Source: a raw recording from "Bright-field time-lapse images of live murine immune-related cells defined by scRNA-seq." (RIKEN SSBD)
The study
The depositors filmed single live mouse cells in bright field, then isolated each with an automated cell picker and assigned its type by single-cell RNA sequencing. One set covers three cell lines (T cell, leukemia, hematopoietic progenitor), the other primary blood CD4+ T, CD8+ T and B cells.

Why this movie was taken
It is one of many single-cell recordings in a collection pairing label-free images with a sequencing-defined type. This cell was assigned to the hematopoietic progenitor line; the three lines were imaged as a mixture (inferred from the file name). No treatment, stimulus or control is recorded; medium, temperature and substrate are unknown. Nikon Ti2-E inverted microscope, 20x objective, one focal plane; grey level is optical contrast and depends on focus, not a reporter. 30 frames, 1 min apart, 0 to 29 min. The field is a 32 x 32 µm crop, apparently re-centred on the cell in each frame (inferred), so travel across the dish cannot be read, and debris or neighbours may shift because the crop moves. Frames were enlarged 4x from 100 x 100 px (now 0.08 µm per pixel), with one fixed contrast and no averaging.

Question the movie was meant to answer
None is stated for this cell; what can be followed is whether its outline, size, rim and internal texture change or stay the same over 29 min.

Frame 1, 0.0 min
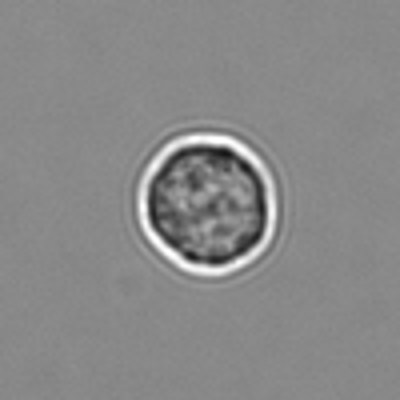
This single cell from a mouse hematopoietic progenitor line is resting as a rounded, intact, non-spread cell about 11 µm across. Cells of this kind normally grow in suspension. A contractile actin-myosin cortex under the plasma membrane, balanced against internal osmotic pressure, keeps them nearly spherical, and local changes in that cortex produce blebs, ruffles or a migrating front. In related progenitors a large nucleus fills most of the cell, leaving a thin shell of cytoplasm with mitochondria and vesicles.

With no label, contrast comes from refractive index and focus. The continuous, sharp rim fits a thick, round cell with an intact membrane. The slightly faceted outline, with no bleb, uropod or lamellipod, suggests a cortex under fairly even tension with small local variations. The mottled interior probably mixes chromatin, nucleoli and organelles, but no nuclear border can be picked out, so I cannot assign the dark patches or the cell-cycle stage. There is no cleavage furrow, and no shrinkage or fragmentation that would suggest advanced apoptosis.

No stimulus is recorded, so the movie probes baseline behaviour: whether the cortex holds this shape over 29 min, and how far the contents rearrange. The field is probably re-centred on the cell, so migration can be read only against a neighbouring mark, such as the faint speck about 9 µm from the cell's centre.

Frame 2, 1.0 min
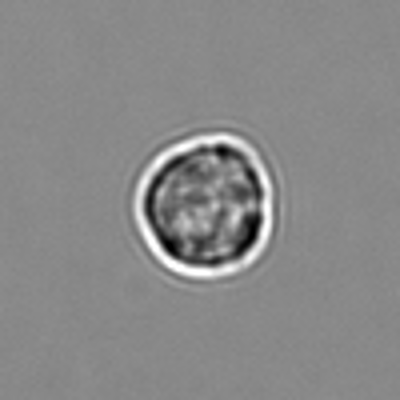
The cell's cortex is already remodelling: within one minute the near-round outline becomes lopsided, with a blunt corner, a flatter flank beside it and a shallow indentation on one side, while the overall diameter barely changes. Shape change without obvious swelling or shrinkage suggests that actin-myosin tension is being redistributed around the surface, tightening where the outline flattens and yielding where it bulges. In other blebbing cells, a bleb expands in about 10 to 30 s before an actin cortex reforms inside it [PMC4632591], so a minute is long enough for such local changes.

The internal mottling has also rearranged, so individual patches cannot be matched between the two times, and the darkest material now lies in uneven clumps under the membrane, notably next to the indentation. Cytoplasm and organelles may have been displaced, but a free-floating cell could equally have rolled, or shifted slightly in focus. The earlier suggestion of fairly even cortical tension therefore holds at most for the first moment. The rim remains continuous, with no detached bleb or sustained front yet.

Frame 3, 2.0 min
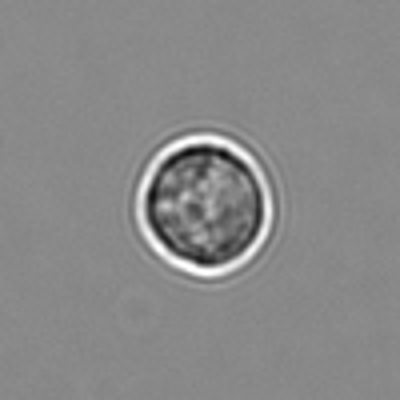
The cell has relaxed back to a nearly round shape within a minute, so the lopsided form at 1 min was transient and not the start of stable polarity. The indentation and blunt corner are gone, and only slight flattening beside a shallow bulge at one end remains. The diameter is essentially unchanged, which argues against marked swelling or shrinkage. Cortical actin-myosin probably evened out its tension and internal pressure pushed the dent back out; alternatively, the cell rolled and turned the dent out of view.

The heavy clumps under the membrane have given way to a thinner, more even dark border, and the interior is finer and lower in contrast, again with no patch that can be matched to the previous minute. Such complete reshuffling fits rolling or a small focus change at least as well as organelle transport, so it weakens the idea that contents were actively gathered beside the indentation. The membrane stays intact, without a sustained bleb or front.

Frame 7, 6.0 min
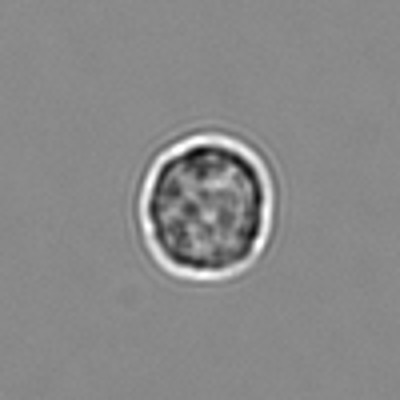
The cell keeps deforming its surface at changing sites, so the distortion at 1 min was probably one of a series and not an isolated event. The cell is still nearly round at 3 min, then develops a shoulder bounded by a notch on one flank at 4 min. By 5 min the opposite flank is flattened beside a blunt corner, with a weakened, interrupted rim. By 6 min that flank has largely smoothed and the cell is slightly elongated and gently scalloped.

Local weakening and recovery of the actin-myosin cortex, producing shallow blebs or ruffles, would fit; in other cells, blebs expand within 10 to 30 s and retract over 1 to 2 min [PMC4632591]. Turning could also bring different irregularities into profile, but only small turns are evident. A dark, round patch with a lighter surround stays in nearly the same place from 2 to 3 min. At 4 min much of the internal pattern reappears turned by roughly 20° in the plane of view, and by 5 min it has probably turned back by a similar amount. Turns this small cannot by themselves carry a shoulder from one flank to the other, which favours real deformation.

With no lasting front, stable polarity is still not evident, and the similar overall size argues against marked volume change.

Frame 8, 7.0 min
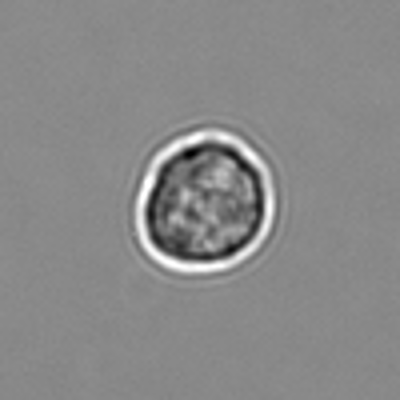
The cortex is still shifting its tension locally: the slight elongation at 6 min has become a lopsided shape with one blunt, narrowed end between two flattened flanks and a broad, smooth opposite end. One of those flanks was already slightly flattened at 6 min, while the other has newly straightened, and the shallow scallops toward the broad end have smoothed out. Stronger actin-myosin contraction along the two flanks, with the cortex between them yielding to internal pressure, would probably produce this form.

A central dark patch and a lighter area near the narrowed end may persist from 6 min in roughly the same places. If so, substantial rolling is less likely over this minute and real deformation more likely, but the finer mottling has changed too much to be certain.

The rim is continuous and overall size is similar, so there is no sign of rupture or marked volume change. One minute of asymmetry does not yet show stable polarity.

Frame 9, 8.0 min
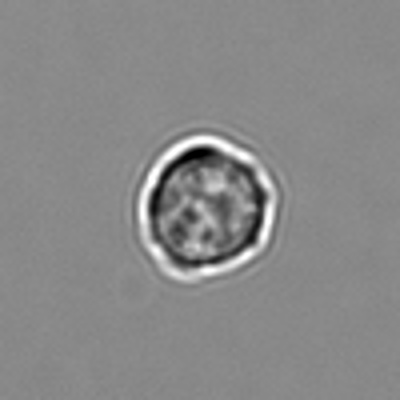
The cortex has now yielded at new sites, so the lopsided shape at 7 min was not the start of stable polarity. The formerly smooth, broad end carries a shallow bulge between two straightened stretches, and a small corner has formed on one side. The rim is weaker at both, as expected where a thin protrusion refracts less light. Small blebs or ruffles would fit: pressure probably pushes cytoplasm out where the actin-myosin cortex or its membrane attachment weakens. The previously narrowed end has rounded out over a thicker dark crescent, perhaps cytoplasm displaced under the membrane, though tilt or focus could also thicken it.

The lighter area near that end and the central dark patch stay in roughly the same places, so real deformation is more likely than substantial rolling. Dark spots near the bulging end look more distinct, but could be organelles or chromatin. Overall size is similar and nothing has detached.

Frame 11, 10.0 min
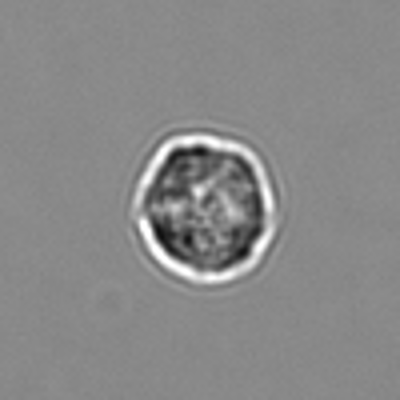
The cell is pushing out and withdrawing small surface protrusions within a minute or two, now with clearer evidence for blebs. The small corner at 8 min enlarges by 9 min into a pointed bulge, and a second bulge appears on the neighbouring flank. In both, a pale gap separates the rim from the dark border beneath, as expected if fluid, organelle-poor cytoplasm lifts the membrane locally. A thin ruffle seen edge-on could look similar.

By 10 min the second bulge has smoothed out and the first is reduced to a low corner on a flatter flank. Reassembly of actin-myosin under the membrane probably drew them back. A corner opposite the first bulge persists from 9 to 10 min with a faint, interrupted rim, while a shallow dent forms elsewhere.

The interior becomes finer-textured and cannot be matched, so rolling or refocusing may contribute. The paired corners do not last as an axis, and overall size stays similar, so neither stable polarity nor marked volume change is evident.

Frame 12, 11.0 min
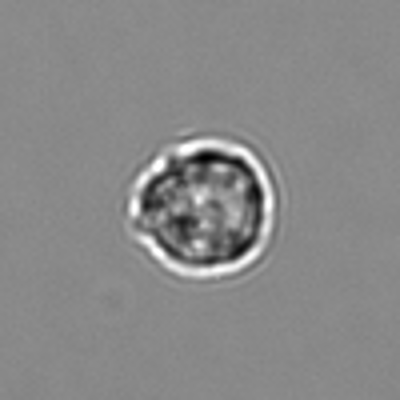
The cell now pushes a broad lobe out from one flank while the rest of its surface rounds up. The lobe grows where the faint-rimmed corner stood at 9 to 10 min, so this weak spot has probably widened and not healed. Notches with an interrupted rim bound the lobe on both sides, and the low corner and dent on the opposite side have smoothed out. Contraction of the actin-myosin cortex around the cell body would probably drive cytoplasm into the yielding region, with the notches marking where the cortex still holds.

Dark, granular material fills the lobe, unlike the pale gaps under the 9 min bulges. This fits either a bleb that has filled with cytoplasm or a broader body deformation. A bright central spot and the lighter area beside it stay in place, so substantial rolling is unlikely this time. The cell's profile is slightly smaller, which could reflect rounding upward or focus as easily as volume loss. Whether the lobe becomes a lasting front cannot be told yet.

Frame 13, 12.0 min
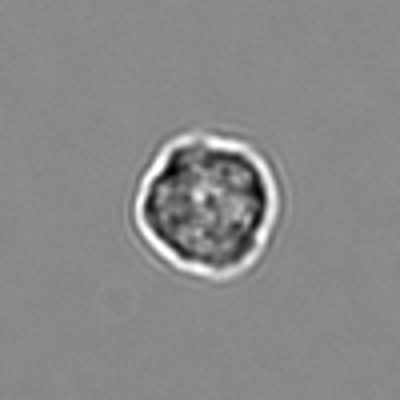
The cell has drawn in its broad lobe within a minute, so the lobe was not the start of a lasting front. The rim is smooth and continuous across that flank and the dark border beneath it is restored, probably because actin-myosin reassembled under the membrane and pulled the contents back.

The cortex has meanwhile yielded on either side of the body. One shallow bulge rises beside one of the lobe's former notches, and another appears roughly opposite, where the outline was smooth. The dark border is weak or greyish under both, and the rim is interrupted at the first, fitting new blebs or low ruffles. Dents with brighter rim segments flank them, probably where the cortex still holds. Pressure displaced from the retracting lobe could have fed these bulges, but one-minute sampling cannot show that order.

The bright central spot and the lighter area beside it again stay in place, favouring real deformation over substantial rolling. The cell's profile covers about 102 µm², the same as at 11 min and close to that at 8 to 9 min, so the broader profile at 10 min was the exception and there is no sign of lasting volume loss.

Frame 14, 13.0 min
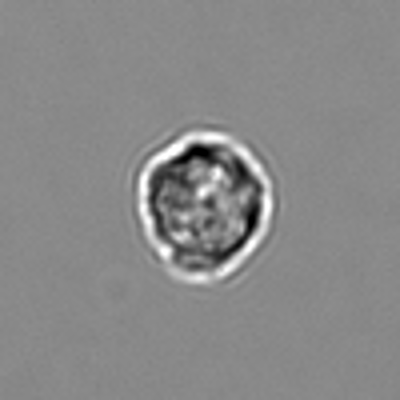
The cell has withdrawn one of its 12 min bulges and enlarged the other, while the whole cell has turned by about 30° in the plane of view. The interior, the dark border and the outline all match the previous minute after that one turn. The prominent bulge therefore sits on the same patch of surface as the bulge that rose opposite the former lobe at 12 min. Its peak now stands about 0.65 µm beyond the mean outline, roughly twice as far as before. The weak spot has probably stayed put in the cortex and been carried round with the cell, and need not have travelled along the membrane.

Where the first bulge had a greyish border and interrupted rim, the rim is continuous over a thick dark crescent, probably because the actin-myosin cortex recovered and drew the contents inward. A bright notch marks one edge of the surviving bulge, and a pale band lies between the cell body and its outer edge, fitting membrane lifted by organelle-poor cytoplasm. A dark line at its base could be remaining cortex, though diffraction could produce it too.

The central bright spot and adjacent dark spot turn together as a pair, as expected if the cell turned as a whole. The bulge elongates the cell slightly, without a lasting front.

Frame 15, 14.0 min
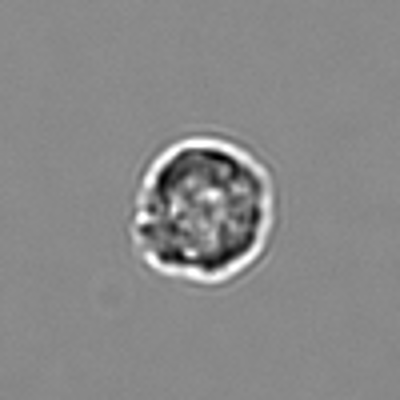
The cell fills the 13 min bulge with granular cytoplasm instead of drawing it in, while the whole cell turns by about another 40° in the plane of view. After that turn the outline, the rim and the dark border match the previous minute, and the bright notch again lies at the bulge. The flank that now yields is therefore mostly the same patch of cortex carried round, and not a new site. This one bleb has been recognisable since 12 min: low at first, then pale and prominent, now lower and dark inside.

The bulge has a faint, broken rim, and dark granules reach almost to its edge, as expected if contents flow in after fluid first lifts the membrane. The rim is now weak on both sides of the notch, so the weakness has probably spread past this former boundary; small blebs side by side or a ruffle would also fit. A strong dark border under a continuous, slightly dented rim adjoins the bulge, probably where the cortex still holds.

The interior matches less well than the border, so some contents have rearranged or tilted, but the central bright spot is still present. Overall size is similar and nothing has detached, so the broken rim need not mean rupture.

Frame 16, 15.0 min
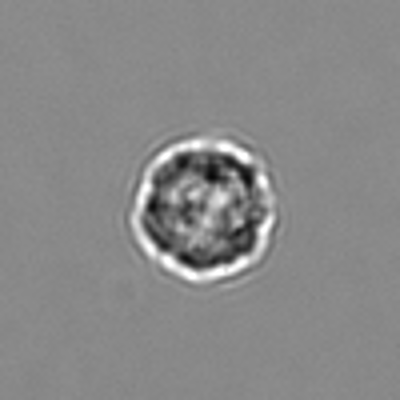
The cell has drawn in the bulge of a minute ago and now yields on roughly the opposite flank. Where the 14 min rim was faint and broken, it is continuous again over a restored dark border. This supports the view that the break was a thin protrusion and not rupture, with actin-myosin probably reassembling beneath it. The bleb first seen at 12 min has thus lasted between two and three minutes or slightly longer, close to the retraction over 1 to 2 min known in other cells [PMC4632591].

The opposite flank, smooth a minute ago, bears a low bulge with a faint outer rim between brighter segments. A small ring with a pale centre lies inside it, perhaps a vesicle or a tiny bleb seen face-on, though diffraction could produce it too. A turn of about 160° could have carried the old bulge there, but the turns over the previous two minutes were only about 30 and 40°, so a new weak spot is more likely. The rest of the outline is gently faceted, suggesting small tension differences around the cortex.

A bright central area persists, but the finer texture cannot be matched at any orientation, so the cell's turn over this minute remains unknown. Overall size is similar, and no lasting front has formed.

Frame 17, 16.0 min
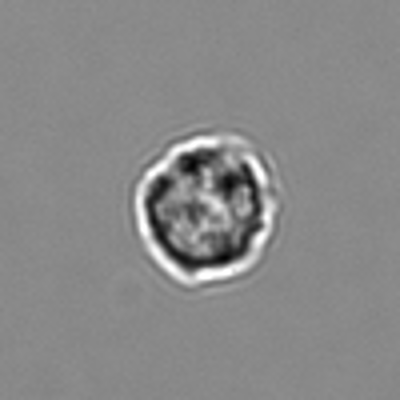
The cell has largely drawn in the 15 min bulge and now yields on the neighbouring shoulder, so this time the weak spot lies next to the last one and not across the body. Where the bulge stood, a strong dark border is back beneath the membrane, probably because actin-myosin reassembled there and pulled inward. Retraction looks incomplete, since a faint, slightly protruding rim remains outside part of that border.

The new bulge has a faint rim and pale contents, and the dark border stops beneath it, fitting membrane lifted by organelle-poor cytoplasm. A bright rim segment ends abruptly at its edge, probably where the cortex still holds. A faint line outside that segment could be thin membrane linking both sites, or diffraction.

The opposite side is smooth over a thick, even border, while a shallow dent has deepened elsewhere. The internal pattern reappears turned by about 24° in the plane of view. That turn carries the old bulge away from the shoulder and not toward it, so the shoulder bulge is a new yielding site. The small ring at 15 min still cannot be matched to the larger pale oval now inside the flank. Overall size is similar.

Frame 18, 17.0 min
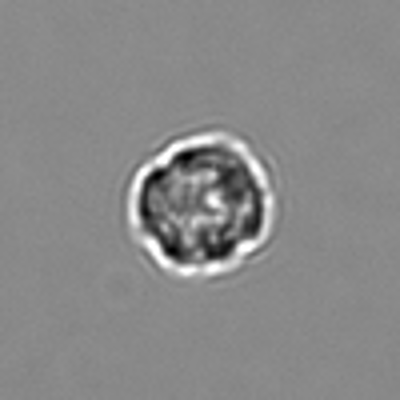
The cell has drawn in the shoulder bulge and now puckers at several sites, so its cortex is unevenly loaded around much of the surface and not just at one weak spot. On the shoulder, the rim is continuous over a thin dark border, and the faint outer remnant on the adjoining flank has mostly gone, probably because actin-myosin re-formed under the membrane and completed the retraction.

The dent already present at 16 min has sharpened, and two new notches bound the opposite end, whose low corner has flattened. Local contraction at the notches, with the stretches between them yielding to internal pressure, would produce this scalloped outline. At that end the thick, even border has broken into dark clumps around a pale gap, perhaps where organelle-poor cytoplasm meets a weakened cortex, though refocusing could also split it.

The dark patches flanking the older dent keep their arrangement, arguing against substantial rolling, although the finer texture has changed. Overall size is similar, and no lasting front has formed.

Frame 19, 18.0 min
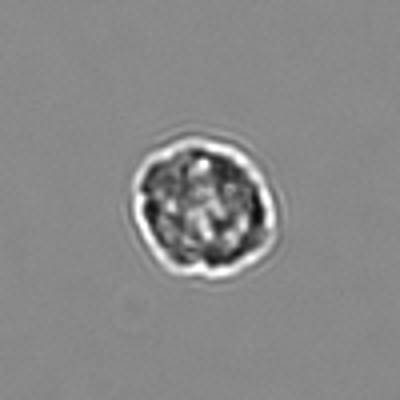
The cell has replaced the scalloped outline of 17 min with two low corners and fewer notches, so the uneven loading did not settle into a fixed constriction. Flanks that were notched are straighter, as expected if local actin-myosin contraction eased there. Which dents smoothed cannot be followed one by one, because neither the outline nor the texture matches the previous minute convincingly at any orientation, and the cell may have turned.

One corner has a fainter rim over grey contents, with the strong dark border stopping on either side. This fits a low bleb beginning to fill with cytoplasm, though a ruffle would look similar. Beside it, beyond a stretch of strong border, the membrane folds inward as a small, sharp notch, probably a site of local contraction or a seam where the cortex still holds. It lies near the pale gap of 17 min as seen here, but with the turn unknown it need not be the same place.

The brightest internal spot now lies near the membrane instead of centrally. If it is the same structure, it moved about 3 µm, more than contents shifted in minutes when the pattern could be followed, so a turn or tilt probably contributed. Overall size is similar.

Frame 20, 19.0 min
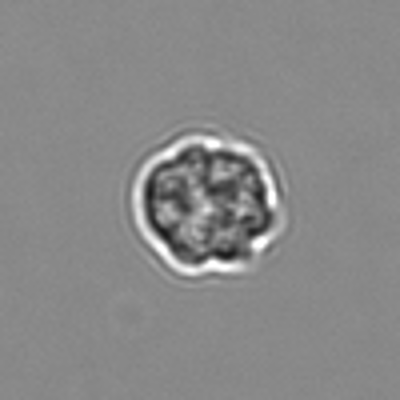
The cell now yields on both sides of a new, tight notch, so the 18 min corner has grown into a bulge and its neighbouring flank has given way too. The corner protrudes slightly further under a faint rim, and a dark border now lines its formerly grey contents. Cytoplasm has probably filled it, with actin-myosin perhaps beginning to re-form beneath the membrane. Across the notch, where the rim was bright and continuous a minute ago, it is now pale and broken over grey contents, fitting a younger bleb or a ruffle edge. The notch probably marks where the cortex still holds.

The nearby infolding persists but has opened from a sharp cleft into a broader dent. The older dent on the opposite flank has disappeared beneath a smooth rim and an even dark border, as if local tension eased there, while a small new notch has formed elsewhere.

The bright spot near the membrane is gone and the texture is reshuffled, so rolling or refocusing may contribute. Overall size is similar.

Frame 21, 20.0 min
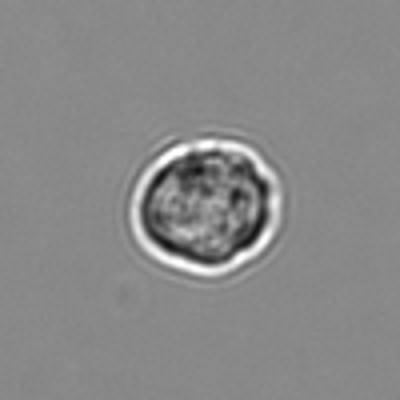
The cell has drawn in the younger of its two bulges but keeps the older corner as a low bulge, and the whole cell has turned by about 30° in the plane of view. After that turn the outline matches those at 18 and 19 min closely. The corner that formed at 18 min is now the low bulge with a slightly fainter rim beside the shoulder dent, so this protrusion has lasted at least two minutes. It already has a dark border, probably because actin-myosin has re-formed under its membrane without yet pulling it fully in.

Across the former tight notch, where the rim was pale and broken, it is continuous again over a dark border, as expected if the cortex recovered there and drew the contents back. The infolding seen beside it persists as a shallow dent on the lower flank. The dent on the shoulder beyond the low bulge is deeper than at 19 min, so the cortex still pulls unevenly. The cell's long axis runs through two low corners that were already present, so the oval is a smoother version of the same shape and not a new axis.

The coarse internal patches have given way to finer texture, with dark clumps gathered toward one side beneath an uneven border. Organelle movement or a tilt could explain this. Overall size is similar.

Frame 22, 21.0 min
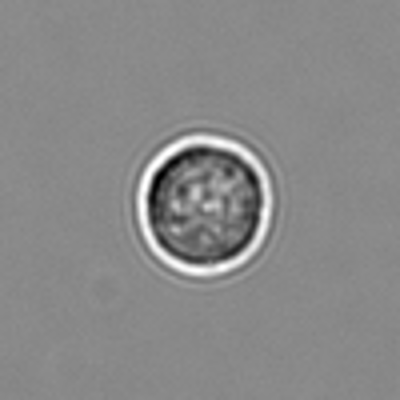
The cell has rounded up into nearly a circle, so tension around its cortex is now about as even as at any point since the first few minutes. The shoulder dent, the low bulge beside it and the lower dent have all gone, and a continuous, uniform rim follows an almost unbroken dark border. An actin-myosin cortex re-formed all around the membrane, with internal pressure pushing the dents back out, would probably produce this. Only a slight flattening and a small kink in the rim remain.

The former long axis has shortened by roughly 1 µm while the other dimension hardly changes. The slightly smaller profile could come from rounding upward as easily as from a little volume loss.

The dark clumps near one side have been replaced by small bright and dark spots around the centre, with no clear match, so rolling or refocusing may contribute. Earlier round phases were brief, so this need not be the end of blebbing.

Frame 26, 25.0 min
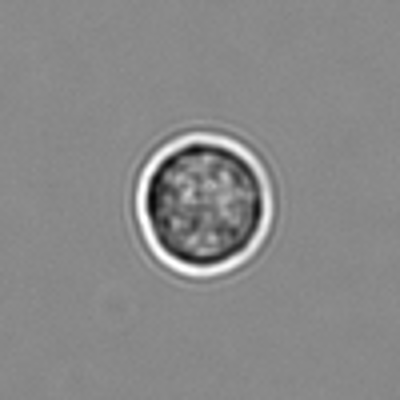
The cell has entered its longest quiet phase so far: over four minutes its cortex makes only shallow facets and pushes out no clear bleb or lobe. It stays nearly round at 22 min. By 23 min one shoulder has flattened beside a blunt corner, with a small kink in the rim, but by 24 min that shoulder has rounded out. Between those two minutes the whole cell turns by about 40° in the plane of view, carrying a second slight flattening round with it. This flank remains a little straighter at 25 min, when a low corner also forms at one end.

The dark border stays nearly continuous beneath these facets, with no pale gap or broken rim, so the membrane probably remains attached to an actin-myosin cortex whose tension still varies slightly. Protrusions facing up or down would be missed.

The internal pattern holds almost still from 21 to 22 min and from 24 to 25 min, and from 23 to 24 min it is recognisable after the turn. Much of the apparent reshuffling is thus the cell turning and not its contents being stirred. Turning also continues while the outline is calm, so it does not depend on blebbing. Overall size is similar, so the smaller profile at 21 min was not the start of progressive shrinkage.

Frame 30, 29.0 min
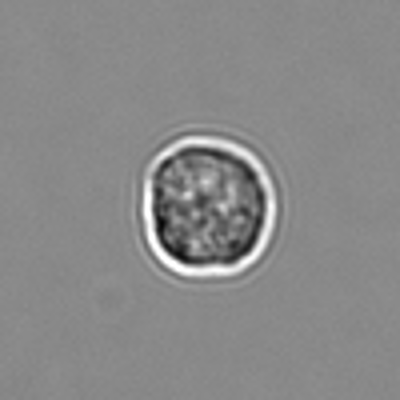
The cell's quiet phase lasts until about 27 min, then its cortex becomes unevenly loaded again. The cell is nearly round at 26 and 27 min, with only slight flattening and a small kink in the rim. At 28 min shallow facets and low corners appear around the outline, and by 29 min one flank has straightened and a shallow dent has formed at the adjacent end. The rim is fainter at the corner above the straight flank, and the dark border is broken into clumps along it. Local actin-myosin contraction at the flank and dent would probably produce this; no clear bleb or lobe has emerged.

The internal pattern shifts by only about 10° from 26 to 27 min, then the cell turns by about 40 to 45° in the plane of view by 28 min with its contents still recognisable. The finer texture at 29 min cannot be matched, so turning or tilt may contribute to the last change.

Overall size is still similar. Against the faint speck beside it, the cell has shifted back and forth by about 1 µm per minute and ends less than 2 µm from where it began, so it shows no directed migration. Across the 29 min, the cell alternates between rounding and short-lived deformation, without visible division, fragmentation or a lasting front; what triggers each episode remains unknown.

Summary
This hematopoietic progenitor cell, about 11 µm across, probably balances actin-myosin tension in its cortex against internal pressure. Where the cortex weakens or detaches, the membrane can bulge; where it contracts, the surface flattens or dents. The cell starts nearly round, deforms briefly at 1 min, relaxes at 2 to 3 min, then changes shape at several sites from 4 to 7 min. Activity strengthens from 8 to 19 min, with probable blebs or ruffles at 9 min and a broad lobe at 11 min. One bleb can be followed from a low bulge at 12 min, through a pale, prominent stage at 13 min, to a granule-filled, broken-rimmed stage at 14 min. A corner formed at 18 min lasts as a low bulge to 20 min. The cell is nearly circular at 21 min and makes only shallow facets until about 27 min; mild flattening and denting return at 28 to 29 min. The whole cell also turns in the plane of view, by about 25 to 45° in some minutes, during both active and quiet phases. It shows no division, fragmentation, lasting front or directed migration.

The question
No question is stated for this cell; whether its outline, size, rim and texture change is partly answered. The outline clearly changes, reversibly: compare the nearly round cell at 0 min with the distorted forms at 8, 14 and 18 min and the smooth form at 21 min. The rim weakens locally at bulges, notably at 14 min, then recovers. Projected area varies by only a few per cent, with no sustained trend, but one focal plane cannot measure volume. Much of the texture change is in-plane turning, because the same pattern can be recognised after the turn (12 to 13, 15 to 16, 23 to 24 and 27 to 28 min); other minutes cannot be matched. Relative to a faint speck beside it, the cell jitters by about 1 µm per minute and stays within about 3 µm, so it goes nowhere, provided the speck is fixed to the dish. Without labels the cortical mechanism remains inferred. Of two other progenitor recordings, one cell keeps a nearly unbroken rim and the other bulges throughout, and both are about 14 to 15 µm across, so this cell's size and rhythm need not be typical.

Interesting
1. The cell's shape activity is clustered, strongest at 8 to 19 min and weak at 21 to 27 min. This could reflect pulsed contractility or recovery from handling. I am fairly sure of the pattern in profile, but not its cause. Longer recordings of many cells with a myosin or RhoA reporter, with and without ROCK inhibition, would test it.

2. The bleb of 12 to 14 min seems to travel round the cell, yet it stays on one patch of cortex while the cell turns by about 70°. I am fairly sure of this, because outline, border and interior agree at 13 min and outline and border at 14 min. The jump across the body at 15 min is less sure, since that turn is unknown. By my estimate, thermal motion would turn a free sphere of this size by some 20° per minute in water, so the turning may be passive; the same estimate gives several micrometres of wandering per minute, more than is seen, so weak contact with the dish may hold the cell in place. Imaging membrane, actin and ezrin in three dimensions every 1 to 2 s, with fixed marks on the dish, would separate turning from travelling blebs.

3. The interior is coarser at 13 to 18 min, with internal contrast about 45% higher than in the round phases. The neighbouring speck keeps a similar appearance, so a shift of the focal plane is unlikely, although the cell itself could have tilted or lifted. Surface folds or displaced organelles during blebbing are my moderate-confidence guess. Z-stacks with membrane, nuclear and mitochondrial dyes would test it.

